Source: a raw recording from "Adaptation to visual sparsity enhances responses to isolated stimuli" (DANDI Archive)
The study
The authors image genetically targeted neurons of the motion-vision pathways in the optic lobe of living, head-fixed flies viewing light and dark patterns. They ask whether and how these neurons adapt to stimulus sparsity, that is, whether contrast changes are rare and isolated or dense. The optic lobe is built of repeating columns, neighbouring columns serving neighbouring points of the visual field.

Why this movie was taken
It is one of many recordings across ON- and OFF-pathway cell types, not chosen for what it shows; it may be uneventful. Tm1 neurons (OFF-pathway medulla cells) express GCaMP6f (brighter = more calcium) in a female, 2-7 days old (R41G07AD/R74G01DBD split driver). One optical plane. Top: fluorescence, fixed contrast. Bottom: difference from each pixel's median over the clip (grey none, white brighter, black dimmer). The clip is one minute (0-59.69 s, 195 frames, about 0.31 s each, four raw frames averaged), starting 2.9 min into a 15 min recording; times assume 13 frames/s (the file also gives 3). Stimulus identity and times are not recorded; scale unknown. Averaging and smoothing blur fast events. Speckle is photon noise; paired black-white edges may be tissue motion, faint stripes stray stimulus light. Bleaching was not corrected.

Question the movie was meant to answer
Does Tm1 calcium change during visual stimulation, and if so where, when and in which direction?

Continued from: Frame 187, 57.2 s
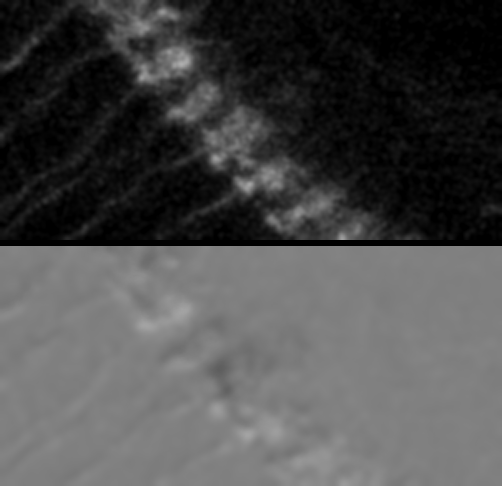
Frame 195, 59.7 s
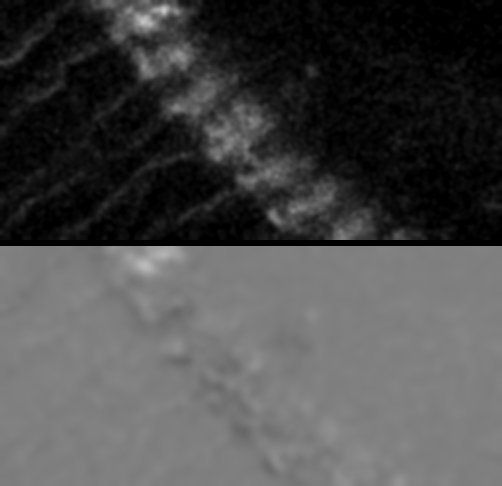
The lower Tm1 columns are back at rest, and activity returns only at the upper end of the row, in small, separate events. The second arbor loses most of its excess by 57.5 s. The outermost axon brightens briefly at 57.8 s while the upper arbor gains little; the deep part of that arbor then rises by about a third at 58.2 s as the axon fades, and is nearly cleared by 58.8 s. A second rise begins at 59.1 s in the tuft and its base, and at 59.4 s the base is up by more than half with a modest gain in the axon entering it, while the outermost axon sits below median. This rise therefore fits the base-axon cell better. By 59.7 s the base is back at rest and only the deep tuft stays raised, so another terminal is probably loaded there.

Elsewhere, paired margins show tissue movement, so those dips are not evidence of inhibition.

Over the minute, Tm1 calcium changes mainly as brief, column-specific increases, dense until about 25 s and sparse afterwards. Local darkening probably drives them, but without stimulus timing neither spontaneous activity nor any adaptation to sparsity can be judged.

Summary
Tm1 neurons carry darkening signals from single medulla columns, largely from L2, to T5 dendrites in the lobula (PMC6338461). The axons and diagonal row of terminals here are probably at that output end. In earlier work, darkening depolarises Tm1, calcium enters and acetylcholine is released; here GCaMP6f reports only the calcium.

The terminals rested near their medians and loaded in brief, patchy bursts that usually cleared within about a second. Upper columns took turns from 4.9 to 9.8 s, then the row fell nearly quiet. A broad burst began in the fifth and sixth arbors at 12.6 s, peaked in the upper, third and fourth at 13.5 s and ended last in the fifth. The third column fired at 16.0 s and again at 17.2-17.5 s. A strong burst built from 22.8 s in the upper, third and second terminals, reached the upper tuft's base at 24.0 s and was gone by 24.9 s. Activity then became sparse: on average 2.7 of nine arbor regions were more than 30% above their medians before 24.9 s, and 0.5 afterwards. Later events were small or brief: the third arbor at 36.9 s, the second at 39.1-40.3 s, a distributed burst at 42.8 s, the lower columns at 55.1-56.9 s and the upper arbor at 58.2-59.7 s.

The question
This movie answers the question partly. Tm1 calcium clearly changes, mostly as brief increases in individual terminals or small groups, sometimes together with the axon entering them. The best evidence is the third arbor with its axon at 17.5 s, the fifth's base with its axon at 14.5 s and the second's base with its axon at 39.1 s. The quiet row at 10.2 s shows the contrast. Dips below median were small in the arbors and often came with movement margins or focus shifts, so no decrease is established. Local darkening is a plausible cause, but without stimulus identity or timing the movie cannot separate evoked from spontaneous activity, or test adaptation to sparsity.

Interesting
1. Activity fell about fivefold after 24.9 s, and transients shortened from roughly 0.9 to 0.5 s at half height. Resting fluorescence fell by no more than about 16%, so bleaching is an unlikely cause. The plane shifted, but many frames at similar focus before and after still differ. A sparser stimulus, adaptation or a change in fly state could explain it. Sure of the drop, unsure of the cause; the stimulus log and a behaviour record would decide.

2. Parts of one tuft fire separately. The second arbor's base and axon peaked at 39.1 s, its deep part at 40.3 s; the upper tuft, and probably the fifth, behaved similarly. Two cells' terminals probably overlap in this plane, though independent compartments of one cell are possible. Moderately sure; sparse multicolour labelling with volumetric imaging would test it.

3. Activity spread from the sixth arbor to both sides at 55.7-56.6 s. The 12.6-14.5 s burst was not a simple pass along the row, since the fifth tuft was loaded early as well as last. Expanding or separate darkenings, chance, or coupling between columns could explain these patterns. Unsure which; map receptive fields, align to the stimulus log and repeat in darkness.

4. Increases far exceeded any credible decrease. In other work Tm1 terminals responded to dark bars but not to bright bars, whereas Tm2 and Tm9 calcium fell to bright bars (PMC8371135), which fits a Tm1 calcium signal that reports darkening only. Low confidence here, since the median baseline and movement also matter. Voltage imaging or recordings during isolated light and dark steps, with a calcium-insensitive reference fluorophore, would test it.

